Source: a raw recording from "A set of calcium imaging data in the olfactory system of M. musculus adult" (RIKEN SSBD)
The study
In vivo two-photon GCaMP imaging (variant not recorded) of the adult mouse olfactory system, comparing activity during nasal airflow (natural breathing, artificial sniffing or continuous flow) and during odors at several dilutions.

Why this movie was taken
One of many recordings in the collection. It films olfactory bulb mitral/tufted cells (dendrites in glomeruli, inferred) with amyl acetate 1:1000 and continuous airflow in place of sniff pulses (odor and airflow inferred from file labels); a companion uses periodic airflow, one artificial sniff per 0.6 s. Both panels show the same 509 x 24 µm strip, 0.66 µm per pixel. Top: fluorescence in gray, lightly smoothed. Bottom: dF/F against the mean of 41-46 s, blurred by 4 µm: black no change, red +30%, yellow +80%, white +150% or more, blue -25%, cyan -50%. 188 frames, 0.106 s apart, each the mean of 3 scans, cover 41.0 to 60.8 s of 315 s. Stimulus times are not recorded; the first of six presentations is inferred at about 48 s from other trials, and the odor may be pulsed. No motion or bleaching correction; detector offset not subtracted.

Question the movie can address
Does fluorescence in this strip change during the excerpt, and if so when, where and in which direction?

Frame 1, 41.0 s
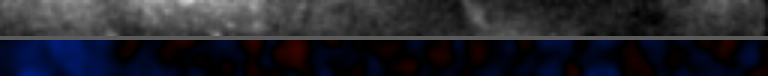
Mitral and tufted cells are the olfactory bulb's output neurons. Each sends an apical dendrite into a glomerulus, where its tuft receives glutamate from the axons of sensory neurons sharing one odorant receptor. GCaMP reports the calcium that enters these dendrites with synaptic drive and spikes, while periglomerular and granule cells can hold the drive down, so an odor may raise calcium in some glomeruli and lower it in others. In other work, many sensory neurons also respond to the pressure of airflow, so sniffing alone paces the bulb. Here continuous flow removes that rhythm, and amyl acetate should test how the dendrites respond without it.

The strip appears to be at rest before odor. Diffuse, uneven fluorescence suggests densely packed dendritic neuropil, strongest toward one end, with a thin oblique process farther along that is probably a dendrite. Most of the tissue lies close to its baseline, and the small scattered patches of both signs are within what noise would give. The exception is a broad stretch at the brighter end, modestly below its own 41-46 s mean. Its calcium may be fluctuating spontaneously or with airflow, though slight tissue movement could do the same; one frame cannot decide.

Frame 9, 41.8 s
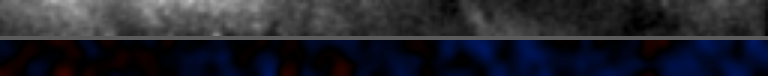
The dendritic neuropil still seems to be fluctuating around rest, with no sustained response. The dip at the brighter end has faded back to baseline over about 0.7 s, so it was a passing fluctuation rather than lasting suppression.

Midway along the strip, the neuropil between the bright half and the oblique process briefly rose about 7% above baseline at 41.4 s, fell to about 3% at 41.5 s, and had lost that rise by 41.7 s. The stretch is about 115 µm long, the size of one large glomerulus or two small ones (median effective diameter about 78 µm in mouse [PMC12686850]), so shared sensory drive to many tufts could produce it. Its speed alone does not rule out calcium, since a fast indicator such as GCaMP6f can decay in about 150 ms [PMC7378796], though the variant here is unknown. The tissue moves sideways by less than half a micrometer, but a slight change in depth remains possible.

By 41.8 s, the dimmer half lies slightly below its mean, where faint fluorescence makes dF/F noisy. These swings set the background an odor response must exceed and outlast.

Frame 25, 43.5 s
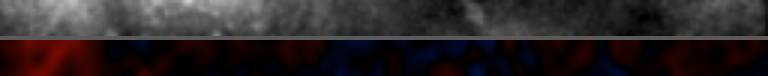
The dendrites at the brighter end have probably just begun a calcium rise together. By 43.5 s, about 70 µm of neuropil, cut off by the end of the strip, stands about 8% above its mean, up to 14% at its core; it was at or slightly below baseline at 43.2-43.3 s. The rise stops abruptly where the adjoining neuropil begins, as expected if it belongs to one glomerulus whose tufts share sensory input and excite one another. It comes well before the inferred odor time, so spontaneous activity or airflow drive is more likely than amyl acetate. In other work, external tufted cells burst spontaneously and can recruit a whole glomerulus.

Neighboring landmarks hold their positions, arguing against a large sideways shift, but focal movement remains possible. Whether the rise outlasts a few frames will help decide.

Elsewhere, weak mid-strip rises of 2-4% came and went at 42.2 and 43.2 s, both inside the stretch that rose at 41.4 s. That leaves a shared, weakly driven glomerulus possible there, but the swings are too small to separate from noise.

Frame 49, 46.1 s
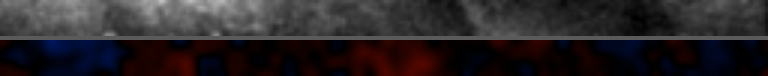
The dendrites show no sustained response, but those at the bright end keep rising and falling together. The 43.5 s rise was gone by 43.6 s, and the neuropil dipped slightly by 44.0 s. A second rise, averaging about 4%, then lasted from 44.3 to 44.9 s before giving way to a dip at 45.1 s; the stretch was up again at 45.7 s and slightly below its mean at 46.1 s. A rise lasting half a second is long enough to be calcium, so spontaneous or airflow-driven input to one glomerulus is plausible.

At 45.7 s the adjoining neuropil rose too, so about 180 µm stood roughly 6% above the mean. A narrow weaker band still lay between the two, so this looks like two stretches rising together rather than one spreading across the border.

The landmarks stay within half a micrometer, so a sideways shift is unlikely. A depth shift could contribute, but it would have to change one stretch while sparing its neighbors.

At 46.1 s about 60 µm of mid-strip neuropil stands slightly above baseline, within the same range of swings. An odor response must outlast them.

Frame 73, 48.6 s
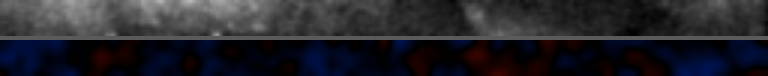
The dendrites show no clear odor response yet, although the inferred odor time of about 48 s has just passed. Odor delivery and GCaMP's own rise add delay, and that time is approximate, so 48.6 s is too early to call this neuropil unresponsive.

Weak fluctuations continue, and neighboring stretches behave separately. The bright end rose about 8-9% at 46.7-46.8 s, then fell to about 7% below its mean at 47.2 s. The adjoining neuropil moved the other way, standing 4-7% above its mean at 47.4-47.5 s. Before odor, neuropil within one stretch rises and falls together, but this shared movement almost vanishes across the borders between stretches. Separate spontaneous or airflow-driven inputs to different glomeruli explain that better than one movement of the tissue, which should affect neighbors together.

At 46.9 s the neuropil just beyond the oblique process stood about 7% above baseline and lost that over the next half second, a rate a calcium signal could follow.

The end of the brighter region has stayed mostly slightly below its mean since 47.0 s, longer than earlier dips apart from a brief recovery at 47.6 s. Interneurons could be holding these dendrites down, but the dip is shallow and began before the inferred odor time, so only a deeper, lasting fall would point to odor-driven suppression.

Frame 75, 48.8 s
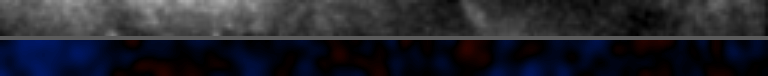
The dendrites at the brighter end sit slightly further below their mean, but this is not yet a clear odor response. Between 48.6 and 48.8 s the shallow dip spread from about 50 to about 70 µm of neuropil and evened out, to roughly 6-8% below the mean. That is no larger than earlier swings. It covers about the same stretch that rose briefly at 43.5 s, so these dendrites may share a glomerulus whose tonic drive goes up and down together. Equally, fluorescence there may be especially sensitive to small changes in depth.

If odor has arrived, periglomerular inhibition or reduced sensory drive could be starting to lower calcium here; the dip needs to deepen and last to support that.

The oblique process stays slightly above its mean over about 20 µm in all three frames. A slight calcium rise in this probable dendrite is possible, but a thin, bright structure would also change this way with a micrometer-scale shift.

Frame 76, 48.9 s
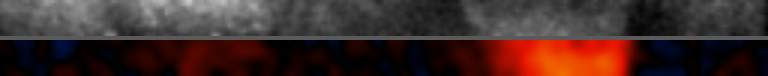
Tufts in one stretch of neuropil, just beyond the oblique process, have abruptly raised their calcium together, the first strong response in this excerpt. Within one frame, about 0.1 s, roughly 90 µm went from near or slightly below baseline to about 45-50% above it at the core, several times larger than any earlier swing. The raw fluorescence brightens too, while the dark neuropil just beyond its sharp far border barely changes, so tissue movement is now an unlikely explanation.

The size and border fit a single glomerulus, where sensory axons sharing one receptor release glutamate onto many tufts at once, and mutual excitation probably helps synchronize them. The timing, about 0.9 s after the inferred onset, fits amyl acetate, though a spontaneous burst is not excluded until the response lasts or repeats.

The dip at the brighter end has largely gone, weakening the suggestion of suppression there. The weak rise in the adjoining bright neuropil is still within earlier swings.

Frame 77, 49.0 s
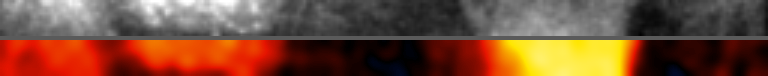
Amyl acetate has probably now reached receptors feeding several glomeruli, because tufts in two more stretches of neuropil have joined the first. Within about 0.1 s, roughly 70 µm at the bright end rose from baseline to about 35% above it, and about 100 µm of adjoining neuropil reached about 40%. A narrow, weaker band separates them, consistent with two neighboring glomeruli. The first responder climbed to about 80-100% with its far border still sharp. Mid-strip neuropil and the far end barely changed, arguing against general brightening or whole-tissue movement.

A spontaneous burst in one glomerulus would not explain three nearly synchronous rises; a shared stimulus would, although a pressure step at odor switching could contribute. The stronger glomerulus also led, as expected if its sensory axons are more sensitive to this odor, though one frame's lead is a coarse measure.

The bright end is excited, so the suggested suppression there now looks wrong, and the adjoining neuropil's weak rise at 48.9 s was probably its onset.

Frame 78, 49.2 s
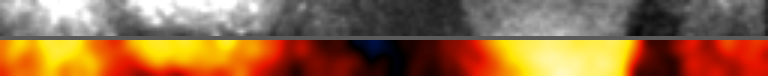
Amyl acetate is probably recruiting glomeruli in sequence, as a fourth stretch of tufts now joins. In about 0.1 s, roughly 60 µm of neuropil at the far end rose from near baseline to about 30-35% above it, and its raw fluorescence brightened. The narrow dark neuropil between it and the first responder rose far less, so light spreading from that neighbor is unlikely to explain the rise.

The two glomeruli at the bright end roughly doubled their responses, to about 60-80%. The first responder reached about 110-120% at its core, though comparing sizes is rough without offset subtraction. Onsets spread over about 0.2 s fit odor concentration building in the nose and crossing the threshold of less sensitive receptors later, but lateral excitation could also delay some tufts.

Mid-strip neuropil stays mostly near baseline, with one dip within noise. It may lack responsive tufts, or inhibition may be holding them down. Its quiet still argues against general brightening, even though the far end no longer does.

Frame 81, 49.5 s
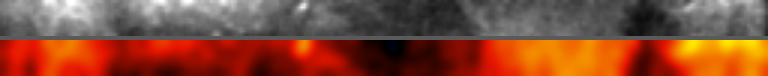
Tufts in the first three glomeruli have passed their peak and are losing calcium, while those at the far end respond later and hold longer. The early three stayed near maximum through 49.3 s and then fell together: the first responder from about 110-120% to 55% above baseline by 49.5 s, the bright end to about 35-45%, and its adjoining neuropil to about 20%. The far-end tufts roughly doubled their response by 49.3 s, reached about 70% at 49.4 s and were still near 60% at 49.5 s, so neither movement nor general dimming explains the fall. The first responder lost about 30% in a single 0.1 s step, so this indicator can follow rapid changes.

A brief burst fits, probably ended by a short odor pulse, periglomerular and granule inhibition, or reduced release from sensory axons. Weaker or slower receptor drive could delay the far-end glomerulus.

A fifth, weaker response appears in the mid-strip, next to the neuropil adjoining the bright end. A roughly 10 µm spot, perhaps a single process, rose to about 45% by 49.3 s, and about 35 µm of neuropil beside it reached 25-30%. Both hold at 49.5 s, as the far end largely does. They could belong to a small or only partly sampled glomerulus. The rest of the mid-strip stays within about 10% of baseline.

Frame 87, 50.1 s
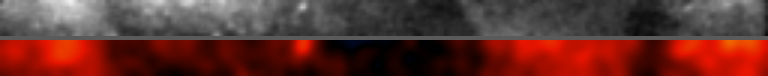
Tufts in the early glomeruli fire a second calcium burst, so the odor response has repeated. The first responder rebounded at 49.6 s, reached about 105-110% above baseline at 49.7-49.8 s, and fell to about 25% by 50.1 s. The bright end and its adjoining neuropil followed at 49.7-49.8 s, reaching about 70-90% and 35% before falling to about 25% and 10%. The same leader recurs about 0.6-0.7 s after the first onsets, too orderly for chance spontaneous bursts.

Pulsed odor is the likeliest cause. A companion recording of this strip, with an artificial sniff every 0.6 s, shows two bursts at nearly the same times. Here the airflow is continuous and the tufts showed no such rhythm before odor, so the odor itself was probably delivered in pulses. Residual breathing, or a cycle of tuft excitation and periglomerular inhibition, could also contribute. Thus the fall at 49.5 s did not mark the end of the response.

Far-end tufts dropped to about 45% by 49.6 s and 36% by 49.8 s, then stood near 43% at 49.9-50.0 s, at most a weak and late rebound. Their sensory axons may adapt or drive them more slowly, or inhibition may outlast the first burst. The mid-strip spot and its neighboring neuropil also held between the bursts. These separate courses, and the quiet of the remaining mid-strip, still argue against movement.

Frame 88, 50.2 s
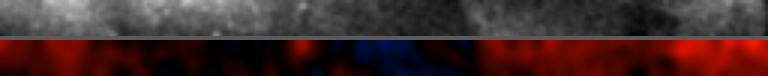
Tufts in the early glomeruli are still losing calcium after their second burst, and the far-end tufts, which had been holding, continue to decline. In about 0.1 s the first responder and the bright end each fell from roughly 25% to about 10% above baseline, while the adjoining neuropil came close to rest. The far end eased from about 30% to 20% and is now the most elevated of the large stretches, as expected if its tufts are driven more slowly or for longer. Drive to the early tufts has probably paused, through a gap in odor delivery or through inhibition.

About 70 µm of mid-strip neuropil slipped to slightly below its mean. Lateral inhibition could lower calcium there, but the dip is no larger than the swings before odor. The large falls continue a decline already under way in the previous frames, so a sudden depth shift is not needed to explain them. If the interval of 0.6-0.7 s continues, a third burst is due at about 50.2-50.4 s.

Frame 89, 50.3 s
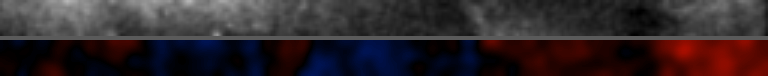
Tufts at the bright end have returned to rest after the second burst, while far-end tufts keep most of their remaining calcium. In about 0.1 s the bright end fell from roughly 11% above baseline to near it, and the first responder eased to about 5%. The far end slipped to about 14%. Each stretch loses calcium at its own pace, which fits sensory drive pausing in the early glomeruli while slower or longer drive sustains the far end, rather than a depth shift of the whole strip.

The neuropil adjoining the bright end has dipped slightly below its mean over about 75 µm, and the shallow mid-strip dip persists, shifted toward it. Periglomerular or granule cells recruited by the bursts could be lowering calcium there, but dips this shallow occurred before odor, and slow drift could contribute. No third burst has started, although the first responder was due to lead it at about 50.2 s.

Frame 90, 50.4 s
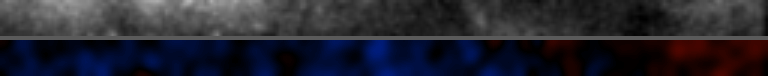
Tufts in the responding glomeruli have now lost nearly all the calcium from their second burst, and even the slower far-end tufts are letting go. In about 0.1 s the far end fell from roughly 14% to 5% above its mean, while the first responder came to rest. A shared pause in odor drive, or inhibition reaching all of these glomeruli, could end the response this way.

From the bright end almost to the oblique process, about 300 µm of neuropil now sits patchily below its mean, mostly by 3-8%. Periglomerular and granule cells recruited by the bursts could be pulling tonic calcium down. However, the dip includes mid-strip neuropil that barely responded, so a slight depth shift or general dimming is also possible.

No third burst has begun, and the time predicted from the first two, about 50.2-50.4 s, has passed or is passing without a rise.

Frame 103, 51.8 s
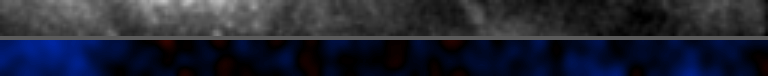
The tufts have stopped bursting, and the predicted third burst did not come: none of the early glomeruli rose through 50.2-50.6 s or by 51.8 s. The response so far is therefore two bursts, not a sustained rhythm. Sensory drive probably ended with the odor pulses, although receptor adaptation or inhibition could also have stopped it. Continuous airflow alone does not visibly restart the bursts here.

Far-end tufts dropped to baseline at 50.6 s, rose again to about 10% at 51.0 s over their whole stretch alone, and were back near rest by 51.2 s. A small late input to that glomerulus is possible, but the rise is close to the size of background swings.

The mid-strip and the first responder stayed about 4-6% below their means for much of 50.4-51.1 s, then eased. After-burst inhibition or a slight drift could do this. The bright-end tufts then fell from their mean at 51.2 s to about 10% below over 70 µm by 51.7-51.8 s. Inhibition after the bursts could lower their calcium, but the same stretch dipped about as far before the response, so spontaneous fluctuation remains as likely. The fall is confined to that stretch, which argues against general dimming.

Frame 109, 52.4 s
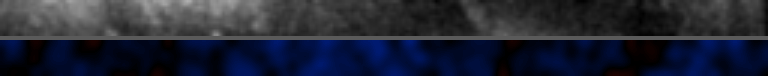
The tufts stay quiet, with no third burst, about two seconds after the second one ended. The bright-end dip held at roughly 7-10% below the mean until 52.3 s, then eased to near baseline by 52.4 s. A dip of about 0.8 s could reflect inhibition or reduced tonic drive, but it began well over a second after the second burst ended, so it is not clearly part of the odor response. The adjoining neuropil only returned briefly to its mean at 51.9 s.

From about 52.1 s most of the strip sits slightly below its mean. By 52.4 s the deepest part, roughly 6-8% below, is about 130 µm of mostly mid-strip neuropil, little of which responded. Averaged over the two seconds since the bursts, the three early glomeruli and the mid-strip lie about 3-5% below their pre-odor means, lower than any period of that length before odor; the far end does not. Reduced tonic drive or broad inhibition could lower calcium this way, but a shallow fall shared by responding and non-responding tissue could also come from slow depth drift or bleaching.

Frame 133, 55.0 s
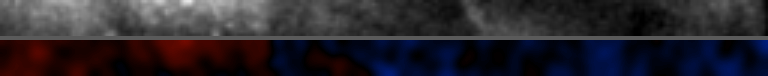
The tufts remain without an odor-sized burst almost five seconds after the second one, but the glomeruli at the bright end are fluctuating weakly. The bright end stood about 5% above its mean over roughly 70 µm at 53.3 s and had lost that by 53.5 s. The adjoining neuropil then rose about 3-4% over about 100 µm from 53.6 s, while the bright end stayed at or below its mean. By 54.9-55.0 s both were raised about 5%, while the dimmer half stayed at or slightly below its mean.

These rises stop near the borders seen during the odor response and do not always coincide, so low-level spontaneous or airflow-driven input to separate glomeruli is plausible. They are many times smaller than the bursts and match the swings before odor. A small depth shift remains possible, but it should move neighboring stretches together. The oblique process's brief 6% rise at 54.1 s is ambiguous.

The recovery above the mean makes bleaching an unlikely main cause of the broad dip at 52.4 s, at least toward the bright end, and gives no sign of lasting inhibition there.

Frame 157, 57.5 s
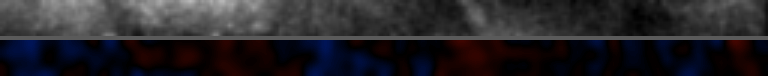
The tufts stay at rest through 57.5 s, more than seven seconds after their second burst, with only weak fluctuations and no new odor-sized response. The bright end peaked at about 8% with its adjoining neuropil slightly raised at 55.3 s; this was gone by 55.8 s, and by 56.2 s most of the strip lay slightly below its mean.

The two glomeruli then diverged. From 56.4 to 57.3 s the adjoining tufts stayed above their mean over roughly 90 µm, reaching about 8%, and about 15% at their core, at 56.8 s. The bright end stayed near baseline and then lay about 7% below over some 70 µm at 56.9-57.1 s. Both had largely eased by 57.5 s. Opposite signs meeting at the border seen during the odor response make uniform dimming or bleaching unlikely, and a rise lasting almost a second fits calcium. Separate sensory input or local inhibition could cause this; a slight tilt or uneven depth shift is less likely but not excluded.

The oblique process swings up about 5% at 56.2 s and slightly down at 56.7 s without moving sideways, so a small depth change or weak activity could explain it. Continuous airflow still evokes no visible rhythm.

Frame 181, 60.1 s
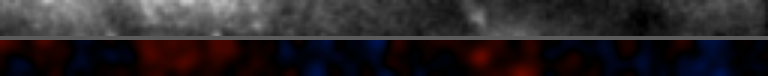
The tufts still show no odor-sized response about ten seconds after their second burst, so the only clear event remains the pair of bursts between 48.9 and 50.4 s. The bright end keeps fluctuating: at 58.3-58.5 s it stood about 7% above its mean, about 10-13% at its core, together with a weaker rise in its adjoining neuropil, over roughly 180 µm. By 58.8 s it had fallen about 5% below, and it was about 5% below again at 59.6 s before returning near baseline at 60.1 s.

The adjoining tufts behave differently, staying weakly raised in nearly all frames and peaking at about 8% at 58.6 and 59.7 s, the second time while the bright end was below its mean. Since the response, the two stretches have fluctuated almost independently across their shared border, while neuropil within each moves together. That fits separate weak inputs better than a shared movement, though uneven depth shifts remain possible.

The oblique process has also stayed mostly slightly above its mean since about 57.5 s. That persistence fits a small lasting displacement in depth or a slight calcium rise.

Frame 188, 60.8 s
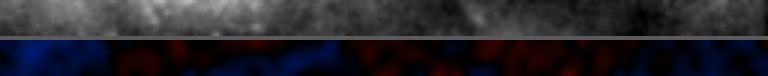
The tufts end the excerpt at rest, with no further odor-sized response. The bright end went from about 3% above its mean at 60.6 s to about 5% below over some 70 µm by 60.8 s, a small swing like those before odor. Its cause, a change in tonic drive or slight movement, cannot be settled from so few frames. The adjoining tufts lost their weak rise by about 60.3 s, so it lasted about four seconds, long enough for a weak separate input or slow local drift but not permanent. The first responder also only wavered, slightly below its mean at 60.5 s and slightly above at 60.7 s.

Across the excerpt, the tufts of four probable glomeruli raised their calcium between 48.9 and 50.4 s. Three burst twice, about 0.6-0.7 s apart, and the far end responded later and more slowly, with at most a weak second rise. A small part of the mid-strip responded weakly and the rest stayed largely silent. Amyl acetate is the likely cause, probably pulsed, but one presentation without recorded stimulus times cannot confirm it. A shallow dip lasted about two seconds after the bursts, but it does not establish suppression.

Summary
Mitral and tufted cells send dendritic tufts into glomeruli, where sensory axons sharing one receptor drive them together and local interneurons can limit the response. GCaMP reports the resulting calcium. From 41.0 to 48.8 s the tufts stayed near rest, with weak swings, mostly under 10%. These swings are shared within each stretch but largely independent across its borders, so weak separate inputs explain them better than movement of the tissue, though depth shifts are not excluded.

At 48.9 s tufts just beyond the oblique process raised their calcium abruptly. The bright end and its adjoining neuropil joined at 49.0 s, and the far end at 49.2 s. The first responder peaked at about 110-120% above baseline. The three early stretches fell by 49.5 s, burst again at about 49.6-49.8 s, and were near rest by 50.4 s. The far-end tufts rose to about 70%, declined slowly with at most a weak rebound, and reached baseline by 50.6 s, apart from a small rise at 51.0 s. A small part of the mid-strip, next to the adjoining neuropil, rose 25-30%; the rest stayed quiet. Only weak fluctuations followed through 60.8 s. Brief, probably pulsed odor drive, shaped by inhibition, is the likeliest explanation.

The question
Yes: fluorescence clearly rises between 48.9 and 50.4 s in four stretches, which are probably glomeruli: the bright end, its adjoining neuropil, the region beyond the oblique process, and the far end. A fifth, weaker rise covers about 35 µm of mid-strip. The 48.8 s frame shows rest, 48.9-49.3 s the staggered onset, 49.5 s the first decline, 49.7-49.8 s the second burst, and 50.1-50.4 s the decay. Single falls below baseline are shallow and also occur before the response (41.0 s). Averaged over about two seconds after the bursts, however, the early stretches and mid-strip lie 3-5% low, below any pre-odor period of that length. Tissue that barely responded shares this dip, so it does not establish suppression.

The movie answers when, where and in which direction clearly for the rises, but only partly for weak changes. It cannot confirm amyl acetate as the cause, since stimulus times are unrecorded and only one presentation is included.

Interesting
1. The early tufts burst twice, about 0.6-0.7 s apart, despite continuous airflow. A companion recording of the same strip, with one artificial sniff per 0.6 s, shows two bursts at nearly the same times. There most of the strip follows the sniffs even without odor; here that rhythm is absent. This favors odor delivered in pulses, but residual breathing or local excitation and inhibition could contribute. The pair is clear; its cause is not proven. Recording the odor valve and breathing, then giving one steady odor step, would separate these.

2. The far-end tufts started later, held their calcium between the early tufts' bursts and barely rebounded. The companion shows a similar late, held response there. Less sensitive receptors, adapting axons or lasting inhibition could explain this. I am fairly confident of the difference, but not of its cause. Repeated trials at several concentrations, with axonal glutamate or calcium imaging, would test input against local inhibition.

3. A roughly 10 µm spot in the mid-strip rose to about 45% by 49.3 s and was still bright at 50.1 s, together with about 35 µm of neighboring neuropil. The same spot and neuropil light up more strongly in the companion, so a chance depth shift is unlikely. It could be an active process at the edge of a small or partly sampled glomerulus. I have moderate confidence. Sparse labeling and imaging at several depths would test this.

